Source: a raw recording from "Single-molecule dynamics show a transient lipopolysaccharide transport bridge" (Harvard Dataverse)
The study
The authors film single dye-labelled subunits (LptA, B, C, D or E) of the machine that carries LPS from the inner to the outer membrane of bacteria (inferred to be live Escherichia coli). Fast movies are for tracking and slower ones for spot lifetimes; conditions include LptC variants and inhibition of LPS synthesis (LpxC), with controls.

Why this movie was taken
It is one of several untreated controls for LpxC inhibition. Grey is labelled LptB, the cytoplasmic ATPase of the inner-membrane complex (subunit inferred from strain numbers; tag and dye unknown). TIRF lights only the cell side next to the coverslip; cell outlines are not shown. No stimulus is recorded. 150 frames, 0.50 s apart, 0 to 74.8 s, the start of a 200 s recording; a 30.7 µm crop at 0.080 µm per pixel. Smoothed, static background subtracted, fixed contrast (brightest objects saturate), no bleach or drift correction. Spots can also vanish by bleaching, blinking or leaving the lit zone; some may be dye on the glass. Brightness and spot counts cannot be compared between movies.

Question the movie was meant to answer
How do LptB spots behave, and how long do they last, without the inhibitor?

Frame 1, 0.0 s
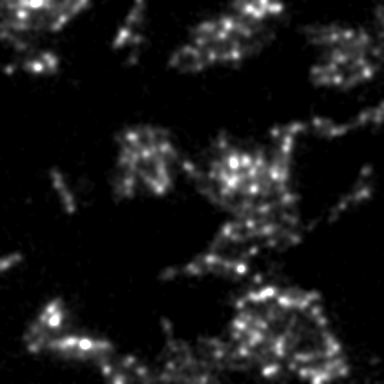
LptB is the ATPase that powers LPS export in E. coli. From other work, two LptB subunits sit beneath LptF and LptG in the inner membrane, where ATP binding and hydrolysis extract LPS and push it through LptC onto a bridge of LptA that reaches LptD and LptE in the outer membrane. A complex joined to such a bridge should be held nearly still, whereas an unbridged one should diffuse in the inner membrane. LpxC catalyses the committed step in making LPS, so these untreated cells, presumably with normal LPS supply, set the baseline for how long LptB spots last.

At the start, LptB is densely populated: compact spots sit amid fainter, continuous signal, in narrow rod-like strips that fit single cells and in broader patches that are probably groups of touching cells. The compact spots probably mark complexes that stay put during the exposure, and the haze may combine moving complexes, free cytoplasmic LptB and overlapping molecules. The brightest spots could be several dyes within one diffraction-limited area, since each complex carries two LptB copies and neighbours crowd together, or dye on the glass. One frame cannot show binding or motion; whether spots persist in place, wander or vanish will begin to separate these states, with bleaching setting a limit on apparent lifetime.

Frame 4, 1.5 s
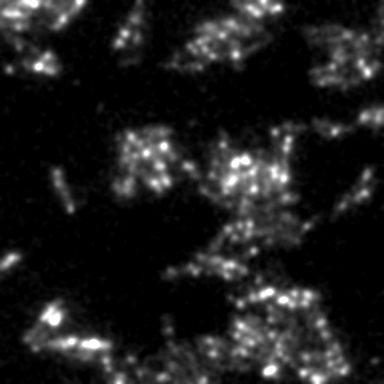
LptB already splits into two behaviours: some spots hold their place while much of the rest reshuffles within seconds. In the crowded central group of cells, a close bright pair and a spot just beside it stay within about a spot width for all 1.5 s, as complexes tethered to an LptA bridge should, although a slow cluster would look the same. A dimmer, isolated spot below the group is just as still, but it sits in a dark gap without visible cell signal, so dye on the glass or a scarcely labelled cell is at least as likely there.

Beside that gap lies a bent chain, probably several short rods touching end to end and side by side. At the end opposite its narrow tip, the brightest spot dims within about 1 s and several weaker spots appear along the chain, while new spots sharpen in the group left of centre. Unbridged complexes diffusing in the inner membrane probably explain much of this: at typical membrane-protein rates they would travel a spot width or more between frames. Blinking, bleaching or chance overlap could contribute, and the crowding prevents me linking individual molecules. The cells keep their positions, so whole-cell movement is not the cause.

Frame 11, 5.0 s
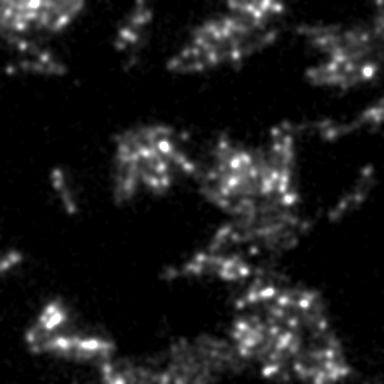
LptB keeps switching between held and mobile states, and spots now appear and then stay put. At the end of the bent chain opposite its narrow tip, a spot emerges by 3.0 s, brightens and holds through 5.0 s. At the lower edge of the crowded group above it, another appears by 4.0 s and brightens in place. A diffusing complex captured by an LptA bridge would look like this, but so would dye recovery or several molecules converging.

Losses occur too: the brightest spot in the small upper-left cell dims after 3.0 s, holds a lower level through 4.5 s and falls sharply at 5.0 s. Loss in two stages suggests at least two labelled molecules leaving or bleaching in turn. In the group left of centre, a spot fades to about half by 3.5 s and is bright again within about a quarter of a micrometre at 4.0 s, so a brief dimming need not mean unbinding; blinking or replacement would fit. The isolated spot in the dark gap persists throughout, as does one of the close pair while its partner fluctuates. The pair's hold therefore lasts at least 5 s counting from the start.

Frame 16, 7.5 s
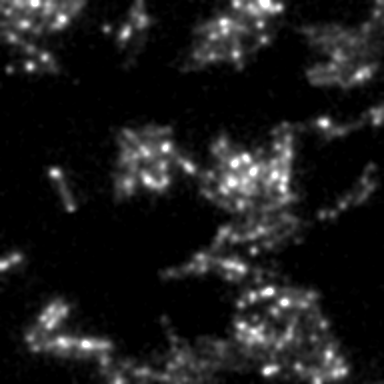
Individual LptB sites now show contrasting lifetimes, so complexes in the same cells are not all held equally. At the lower right edge of the crowded central group, the spot that had built up by 5.0 s dims sharply within 0.5 s, partly recovers nearby at 6.0 s and is weak by 7.5 s. That is a stay of only a second or two, unless it blinked or bleached. Beside the close pair, by contrast, a site visible at 6.0 s stays put and brightens through 7.5 s, as bridge capture, or more labelled LptB joining it, would produce.

One member of that pair persists, giving a dwell of at least 7.5 s if it is the same molecule throughout; the isolated spot in the dark gap also persists, but without visible cell signal there it need not be bridged LptB. The end of the bent chain dims around 6.0 s and brightens again almost in place by 6.5 s, so site lifetime need not equal molecular lifetime. In the small rod at far left, LptB sharpens at one pole from 6.5 s, possibly helped by membrane curvature there.

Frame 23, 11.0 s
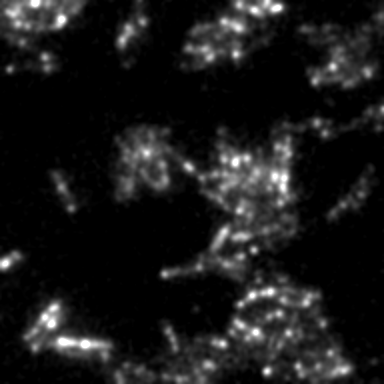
LptB alternates between brief local concentrations and spread-out signal, while a few sites stay occupied far longer. In the short rod below the crowded group, LptB sharpens at one end by 8.0 s, peaks at 8.5 s, then becomes a streak along the cell from 9.0 s. Release followed by diffusion would explain this, since molecules moving during an exposure blur along their path, but other labelled molecules entering the lit zone would look similar.

Several stays are short. The polar spot in the small rod at far left fades within about 0.5 s of 7.5 s, weakening any case for stable polar retention; the site beside the close pair also dims by 8.0-8.5 s, so its earlier brightening did not mark a long hold. In the bent chain, a spot flares at 9.0 s and fades by 9.5 s. At 10.5 s LptB gathers at the chain's narrow tip in the same half second that signal about 2 µm farther in drops. One molecule moving is possible, but a darker gap separates the tip from the next rod, so two independent events fit as well.

One member of the pair persists for at least 11 s, as a bridged complex would. The isolated spot does too, but it may be dye on the glass.

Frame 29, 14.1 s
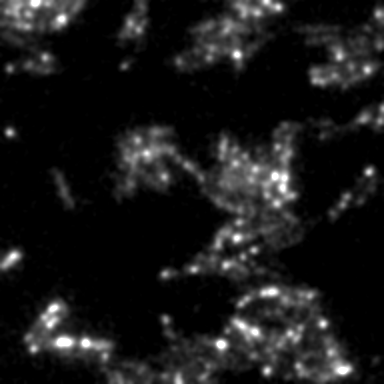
LptB moves between held and mobile states within single cells. In the short rod below the crowded group, the streak at 11.0 s gathers into a spot at the rod's upper end by 11.5-12.0 s, then spreads into faint signal by 13.1 s. Because signal returns after the earlier streak, diffusion within one membrane with brief slowing is more likely than bleaching, though a newly arrived molecule could look the same.

Inside the crowded group, a site appears at 12.0 s, is brightest and elongated at 13.1 s, and is faint by 14.1 s. Two or more LptB molecules probably met there briefly. Next to it, the bright member of the close pair ends a hold of at least 13.6 s: it drops sharply by 14.1 s and leaves only a weaker spot in almost the same place. Release or bleaching of part of a small cluster of labelled LptB would look like this.

At far left, a spot arrives at 13.1 s where no cell signal is visible and stays put. It is probably dye or protein on the glass, so immobility alone cannot prove bridge attachment. The isolated spot in the dark gap is likewise still there after 14 s, at unchanged brightness, as a single dye would be.

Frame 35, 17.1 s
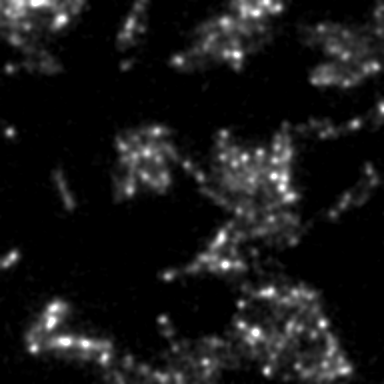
LptB complexes begin and end holds independently, even within neighbouring cells. In the bent chain, a dim site near the middle brightens from 15.1 s and stays compact in place from 15.6 to 17.1 s, while a spot beside it lasts only about a second. Capture by an LptA bridge could produce this, but because the site was already occupied, a second labelled LptB joining it or dye recovery fits equally well.

The isolated spot in the dark gap holds a constant brightness through 16.6 s and is at less than half by 17.1 s. A flat level followed by a sharp fall is what one dye does when it bleaches, goes dark or leaves; with no cell signal beneath it, this need not be the end of a bridge. At the left edge of the large lower group, a bright site fades over 0.5-1.5 s, more like departure in steps from several molecules than a single bleaching event.

In the short rod, LptB's peak shifts toward the lower end by 16.1 s and back up by 17.1 s, as membrane diffusion would allow. Meanwhile the weaker spot left at the site of the close pair persists.

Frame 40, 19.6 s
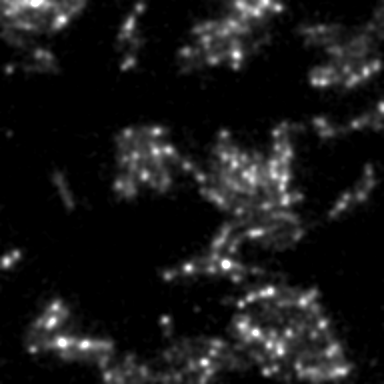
LptB keeps entering holds in the bent chain while the neighbouring short rod shows signal spreading out again. One rod in from the chain's narrow tip, a spot emerges at 17.6 s, strengthens by 19.1 s and has stayed in place for 2 s. A compact spot about 0.4 µm away had faded around 16 s, so this may be capture of a diffusing complex by an LptA bridge, re-capture of one already nearby, or dye recovery. The middle site that brightened at 15.1 s also holds, so that stay now exceeds 4 s. In the short rod, LptB stays concentrated near the upper end through 18.6 s, then becomes a streak along the cell by 19.6 s, probably as molecules resume diffusing.

The probable glass-bound spot at far left, present since 13.1 s, dims in steps from 18.1 s and is barely visible by 19.1 s. Without membrane or bridge it stayed at full brightness for about 5 s, so bleaching, blinking or detachment can end spots on the same timescale as many LptB holds.

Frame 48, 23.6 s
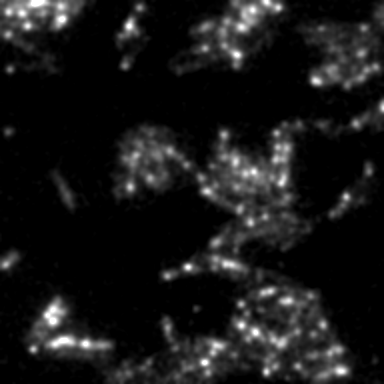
LptB ends an added hold in the bent chain while other sites there stay occupied, showing that dwells end site by site. The bright middle site is intact at 20.1 s, falls by 21.1 s and by 21.6 s is back near the dim level it had before 15.1 s. That looks like loss of one added molecule after about 5-6 s, with another still in place. From 22.1 s, LptB signal builds again slightly along the chain, then stretches into a streak by 23.6 s. Release followed by diffusion would explain the streak, but bleaching at the first site and newly arriving molecules fit too. The spot that emerged at 17.6 s, one rod in from the narrow tip, has now stayed in place for about 6 s, and the tip itself remains occupied, as bridge capture would allow.

In a small rod below the chain, LptB is compact at one end through 21.6 s, then spreads along the rod by 23.1 s, probably as a held complex becomes mobile.

The probable glass-bound spot at far left is seen again by 22.1 s, slightly displaced and at only about half its first brightness. Blinking, or a loosely held object shifting, would fit better than complete bleaching.

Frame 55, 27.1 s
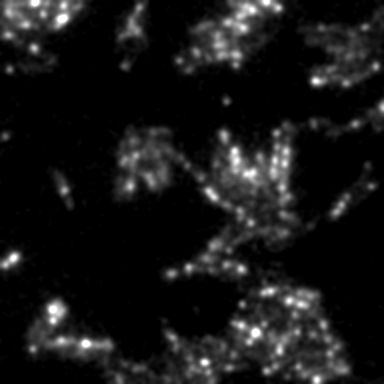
LptB re-enters a hold in the bent chain, then signal appears farther along it. The streak at 23.6 s condenses into a compact spot that stays put from about 24.1 to 25.1 s. By 26.1 s that site is weak and a spot roughly 0.8 µm farther from the narrow tip holds through 27.1 s. Release and recapture by another LptA bridge is possible, as is loss at one site and arrival of a different molecule at the other. Meanwhile the spot that emerged at 17.6 s has stayed about 9.5 s, though it is dimmer.

The isolated spot in the dark gap, lost after 16.6 s, flashes back in exactly the same place for one frame at 24.6 s. Its disappearance was therefore probably a long dark state or the loss of one of several dyes there; an ending need not mean release.

In the slender cell bordering the crowded group, LptB concentrates by 25.1 s but is a row of spots along the cell by 26.1 s, as briefly clustered complexes dispersing would look.

At far left, the spot that seemed glass-bound is faint and about half a micrometre away by 26.6 s, so it either moved or was replaced; firm attachment to glass is less certain.

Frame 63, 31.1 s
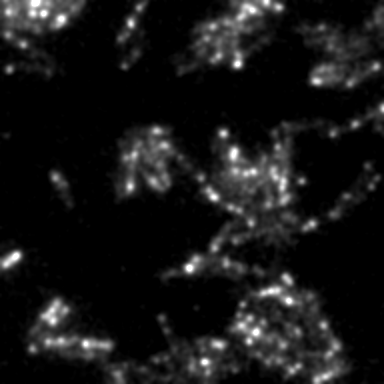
LptB strengthens one held site in the bent chain while its neighbours turn over. The site first occupied at 17.6 s, one rod in from the narrow tip, stays in place but brightens by 28.6 s and remains bright through 31.1 s, while signal at the narrow tip fades. A second labelled complex may have joined it, or a dark dye recovered. Occupancy now reaches 13.5 s, but need not be one molecule's dwell.

The spot farther from the tip peaks at 27.6 s and weakens by 28.6 s; a bright spot then appears about 1.1 µm back toward the tip at 29.1 s and dims over 2 s. Release, diffusion and brief recapture could cause this, as could two different molecules.

In the small far-left rod, LptB goes from a mid-cell spot to haze by 28.6 s, then gathers near one pole by 30.6 s, consistent with a complex becoming mobile and slowing again. An isolated spot outside visible cell signal vanishes between 29.6 and 30.6 s, so not every disappearance reports bridge release.

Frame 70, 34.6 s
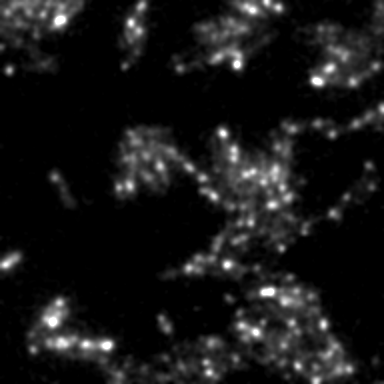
LptB concentrates at the middle of the bent chain while the site near its narrow tip loses signal. The site occupied since 17.6 s starts to dim just after 31.1 s and over about 2 s falls to roughly 60% of its brightness, where it stays through 34.6 s. One or more labelled complexes leaving or bleaching would explain this, and the partial loss fits the earlier idea that a second complex had joined. About 3 µm farther from the narrow tip, a loose streak at 31.6-32.1 s gathers into a compact spot by 33.6 s and stays put for at least 1 s. Diffusing LptB captured by a bridge would look like this, but it forms at a site already occupied, so a second molecule joining fits too.

At the top of the large lower group, a streak likewise contracts by 33.1 s into a very bright, slightly elongated patch that holds through 34.6 s. Its shape suggests two or more neighbouring LptB molecules, so its duration should not be read as one complex's dwell.

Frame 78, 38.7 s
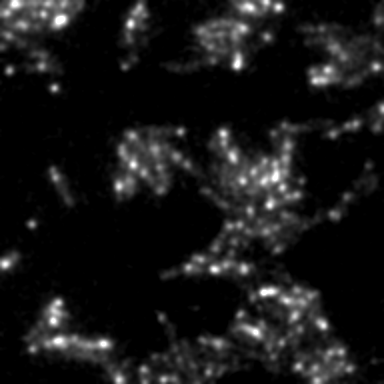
LptB keeps ending short holds while other sites in the same chain of cells stay occupied. In the bent chain, the spot that condensed at 33.6 s weakens by 35.1 s and gives way to a loose row of signal by 36.6 s. Two compact spots are then present by 38.7 s, about 1 µm nearer the narrow tip and 1.4 µm farther away. Release, diffusion and recapture could produce this, as could unrelated molecules, perhaps in adjoining rods. The site occupied since 17.6 s fluctuates in place, now for about 21 s.

At the lower edge of the crowded group, a spot holds from 35.1 to 38.2 s, then dims within 0.5 s, as one complex releasing or one dye bleaching would. In the slender cell to its left, a row of spots becomes a faint continuous strip, so the LptB left there probably diffuses.

The elongated patch in the lower group separates slightly into two lobes, supporting two or more molecules. Immobile spots appear outside visible cells by 36.1 and 38.2 s, again showing that stillness alone does not identify bridged LptB.

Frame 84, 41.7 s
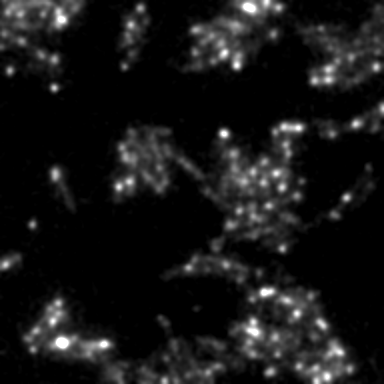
LptB again turns over within the bent chain while the site near its narrow tip stays occupied, now for about 24 s. Of the two spots present at 38.7 s, the nearer one holds until 40.2 s and then fades as a site about 1 µm farther from the narrow tip brightens, itself fading by 41.7 s. Both sites carry signal at 40.7 s, the second was already occupied, and they may lie in neighbouring rods, so different molecules fit better than a hop by one complex. The farther spot disappears at 39.7 s and returns almost in place at 40.2 s, as blinking or rapid replacement would look.

Inside the crowded group, one site flares within 0.5 s and fades over about 2 s, more like several molecules leaving than one-step bleaching. At the group's upper right corner, a faint strip becomes a row of spots that stays put from 39.7 s, through captures or molecules entering the lit zone. In the slender cell, by contrast, LptB forms a streak by 41.2 s, probably diffusing along the membrane.

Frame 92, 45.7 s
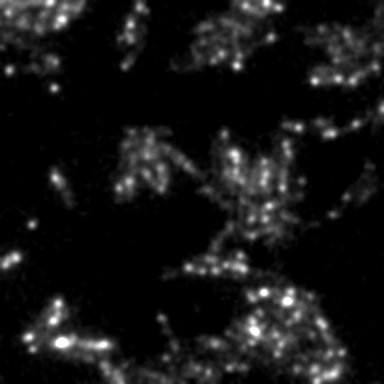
LptB passes through short holds at several places in the bent chain while the site near its narrow tip stays occupied, now for about 28 s. At the chain's middle site, standing signal brightens within 0.5 s to a strong spot at 42.2 s, stays put through 43.2 s, and is back to its dim level by 43.7 s as signal brightens about 1.3 µm toward the tip. That signal then dims, and by 45.2-45.7 s LptB occupies a row of compact spots along the chain. Release, diffusion and separate recaptures could produce this, as could molecules entering the lit zone or sitting in adjoining rods.

At the crowded group's lower edge, a spot holds through 43.7 s and is gone by 44.2 s, as release or one-step bleaching would look. At its top, a bright spot drops after 44.2 s, but the site about 1.7 µm below was already brightening, so a simple hop by one complex is unlikely. Between them, discrete spots give way to parallel streaks by 45.7 s, probably LptB diffusing along neighbouring cells.

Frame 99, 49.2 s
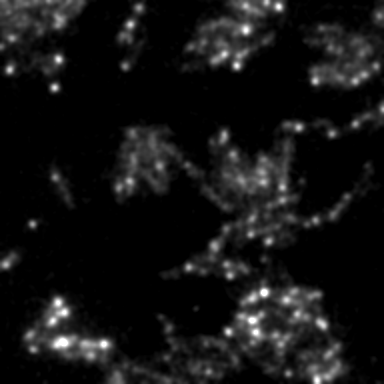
LptB ends one strong hold while its immediate neighbour stays put, again showing independent release or dye loss at each site. At the top of the large lower group, two very bright spots sit about 2 µm apart; the one deeper in the group is intact at 46.2 s, dimmer and spread at 46.7 s and gone by 47.2 s, while the other persists through 49.2 s. Loss that fast would fit departure of one complex or bleaching partway through an exposure, although that brightness could include several dyes.

In the short rod, LptB gathers toward the lower end by 47.2 s, also appears near the upper end at 48.2 s, then is compact at the lower end from 48.7 s. Two occupied positions at once mean this need not be one molecule shuttling. In the bent chain, the row of spots thins away from the narrow tip, but the site near the tip remains occupied, now for about 31.5 s. In the lower crowded group, three discrete spots dissolve by 47.2 s and oblique streaks follow by 48.7 s, probably LptB diffusing along adjacent cells.

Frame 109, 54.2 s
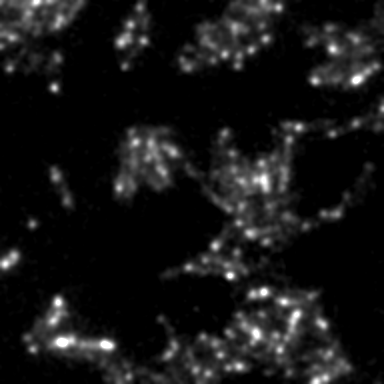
LptB cycles from held to mobile and back in the short rod below the crowded group. Its compact spot is a streak along the rod by 50.2 s, stays spread until about 52.7 s, then is compact again at nearly the same site from 53.2 to 54.2 s. Release, diffusion in the inner membrane and recapture near the same bridge would explain this, though a different molecule could have arrived.

At the crowded group's right edge, LptB holds through 51.2 s and stretches along the cell at 51.7 s; a spot about 1 µm away peaks at 52.7 s and fades by 53.2 s. The first site is still occupied at that peak, so the brief spot may be a second molecule slowing for about a second rather than the first one moved. In the lower group, a compact spot likewise becomes a streak by 54.2 s, while a bright site nearby stays put throughout. The site near the bent chain's narrow tip remains occupied, now for about 36.5 s.

Outside visible cells, a still spot of steady brightness present from 50.7 to 53.2 s is gone by 54.2 s, so such few-second stays are not unique to bridged complexes.

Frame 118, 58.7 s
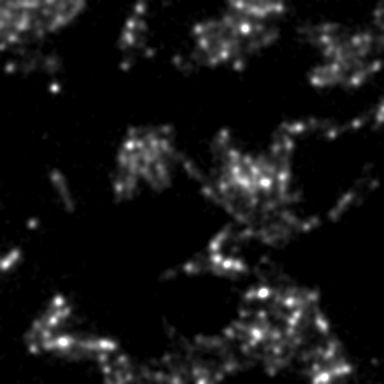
LptB piles up around the junction of the short rod and the bent chain, through several local holds rather than one molecule settling. In the short rod, the spot held at 54.2 s grows a streak toward the upper end by 55.2 s and becomes two bright lobes at 56.2-57.2 s. By 58.2 s the upper lobe weakens while the lower stays occupied. Two lobes at once suggest at least two labelled LptB, a mobile one probably pausing beside a held one.

In the chain, the brightest spot fades by 55.2 s. The middle site near it strengthens by 57.2 s and holds through 58.7 s, while a site about 1.3 µm nearer the tip is replaced around 58.2 s by one roughly 0.9 µm farther back: recapture or separate molecules, perhaps in adjoining rods. The site near the narrow tip is still occupied, now for about 41 s.

In the crowded group, a bright site dims by 55.2 s and refills by 58.2 s, through blinking or replacement. In the small far-left rod, one pole stays occupied while the spot near the other dissolves into a streak by 58.7 s, probably as that LptB becomes mobile.

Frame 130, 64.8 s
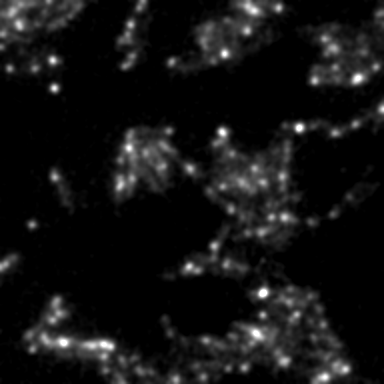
LptB clears quickly from the junction between the short rod and the bent chain, yet sites beside it stay occupied. By 59.7 s the bright row there has shrunk to weak spots, while the short rod's lower site remains compact through 64.8 s, though dimmer at the end, an occupancy of about 11 s since 53.2 s. Several short holds probably ended close together, by release or dye loss. The site near the chain's narrow tip is occupied for about 47 s now; a second spot about 0.7 µm away is distinct at 61.7 s, weak at 62.8 s and back by 63.8 s, so LptB visits or blinks beside it.

In the slender cell leading to the crowded group, a spot appears abruptly at 59.2 s out of weak signal and is still in the same place at 64.8 s, as capture of diffusing LptB by an LptA bridge would look. In the lower crowded group, one site appears by 61.7 s and another about 1 µm away by 63.8 s. A bright spot outside visible cells stays still throughout, so such holds alone cannot establish bridging.

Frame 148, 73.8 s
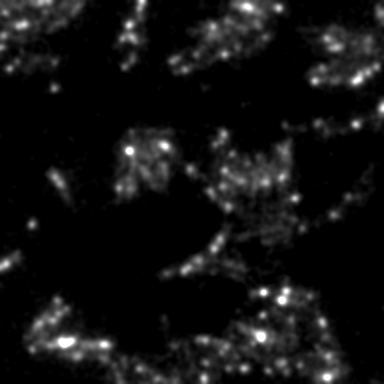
LptB leaves a long-occupied site in the bent chain within one frame, while holds around it continue. The chain's middle site, which had kept a compact spot in place since at least 15.1 s beneath several brief brightenings, is intact at 68.0 s and down to surrounding haze by 68.5 s. After some 53 s of occupancy, release or bleaching of a last labelled LptB would look like this. The site near the narrow tip stays occupied, now for about 56 s; it is elongated along the chain by 72.3 s, so it probably includes more than one LptB by then.

In the lower part of the crowded group, two side-by-side spots last through 67.8 s. The left one is faint by 69.3 s; the right one holds through 70.8 s, about 8 s in all, and by 72.3 s mostly weak, streaky signal remains. The haze does not visibly brighten, so bleaching or exit from the lit zone may contribute.

In the group left of centre, LptB brightens at two sites by 70.8 s and both hold through 73.8 s, as bridge capture or several labelled complexes meeting would look. In the short rod, signal is spread at 67.8 s, compact at 69.3 s and 72.3 s, and stretched between and afterwards, fitting repeated brief slowing.

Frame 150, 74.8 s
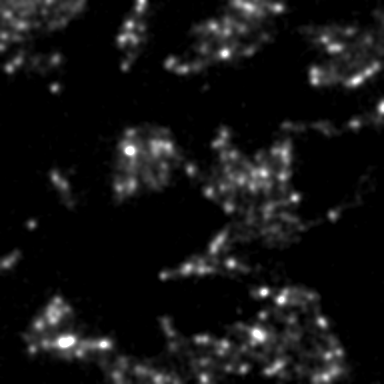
LptB ends the clip as it began, with capture-like and release-like events running side by side within a second. In the bent chain, haze about 3.5 µm from the site near the narrow tip is a weak streak at 74.3 s and a compact spot at 74.8 s, as a diffusing complex slowing on an LptA bridge would look; one frame cannot show that it stays. LptB also sharpens at the narrow tip, while the site near it stays occupied, now for about 57 s. In the slender cell, the spot that appeared at 59.2 s is still in place after about 15.5 s, somewhat dimmer.

In the group left of centre, one of the two bright sites that formed by 70.8 s spreads into a dimmer, wider patch by 74.8 s while the other holds. Spreading favours several molecules separating over a single bleaching event. The short rod's two lobes merge into a streak, probably LptB moving again.

Without the inhibitor, LptB therefore shows mobile signal, holds of seconds and sites occupied for tens of seconds. Crowding, blinking and bleaching keep these from being true bridge lifetimes.

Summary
LptB is the ATPase that helps extract LPS from the inner membrane. From other work, an LptA bridge links its complex to the outer membrane, so bridged LptB should stay nearly still while unbridged LptB diffuses. Here both behaviours ran side by side throughout, while total LptB signal in the cells fell by about a third, probably mainly by bleaching. By 1.5 s some spots held place while neighbouring signal reshuffled. In the bent chain of short rods, the middle site brightened at 15.1 s, lost the extra signal by 21.6 s, brightened again several times and emptied within one frame at 68.5 s. The site near the narrow tip stayed occupied from 17.6 s to the end; its brightness stepped up by 28.6 s and fell over 2 s after 31.1 s, so it hosted several molecules for part of that time. In the short rod, LptB switched repeatedly between compact and streaked, as at 49.2 and 74.8 s. These changes fit capture and release, but no bridge was seen directly.

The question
Partly answered. Without the inhibitor, LptB mixes mobile signal with stationary spots. Counting spots that stayed within about 0.2 µm, 220 lasted at least 5 s, 100 at least 10 s, 48 at least 20 s and 7 at least 60 s. Chance overlap in this crowding mimics stays of about a second but not of 5 s. One clean start was the slender-cell spot of 59.2 s, which outlasted the clip. Site occupancy is not necessarily a molecular lifetime, since molecules can replace or join each other, and the clip cuts off longer holds. Off-cell spots also sit still, some for 3-5 s and two at least 36 s to the end; the isolated spot that lasted to 16.6 s lay where no cell signal was visible and flashed back at 24.6 s, so it is not a safe LptB dwell. Bleaching therefore need not end few-second holds, but blinking, detachment and exit from the lit zone confuse endings. Other work finds that blocking LpxC leads to loss of LptA and LptD (PMC8727689), predicting fewer bridges. Two inhibitor movies kept a similar share of 5 s holds to 10 s, but this crude comparison with sparser spots cannot settle the inhibitor's effect.

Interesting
First, LptB reoccupies particular sites, such as the chain's middle site, where it brightened at about 15, 29, 34, 42 and 57 s. Bridges could cluster there, perhaps at stable LptD patches; overlapping dyes, cell contacts or curvature could mimic this. Confidence is moderate for reuse, low for cause. Two-colour LptB and LptD imaging at sparse labelling, against randomised positions, would test it.

Second, LptB in the short rod often pauses for a second or two, yet its lower end stayed occupied from 53.2 to 64.8 s. Bridges may form incompletely or fail quickly, or LptB may simply slow or overlap by chance. Confidence is low. Faster tracking with LptC variants that cannot join LptA would show whether pauses need bridging.

Third, LptB-channel spots persist at or beyond visible cell edges: one beside the small upper-left cell lasts the whole clip, and two off-cell spots that appear near 36 and 38 s remain at 74.8 s. They could be stuck dye, debris or sparsely labelled cells. Stillness is clear, identity uncertain. Cell outlines and unlabelled-strain controls would decide.

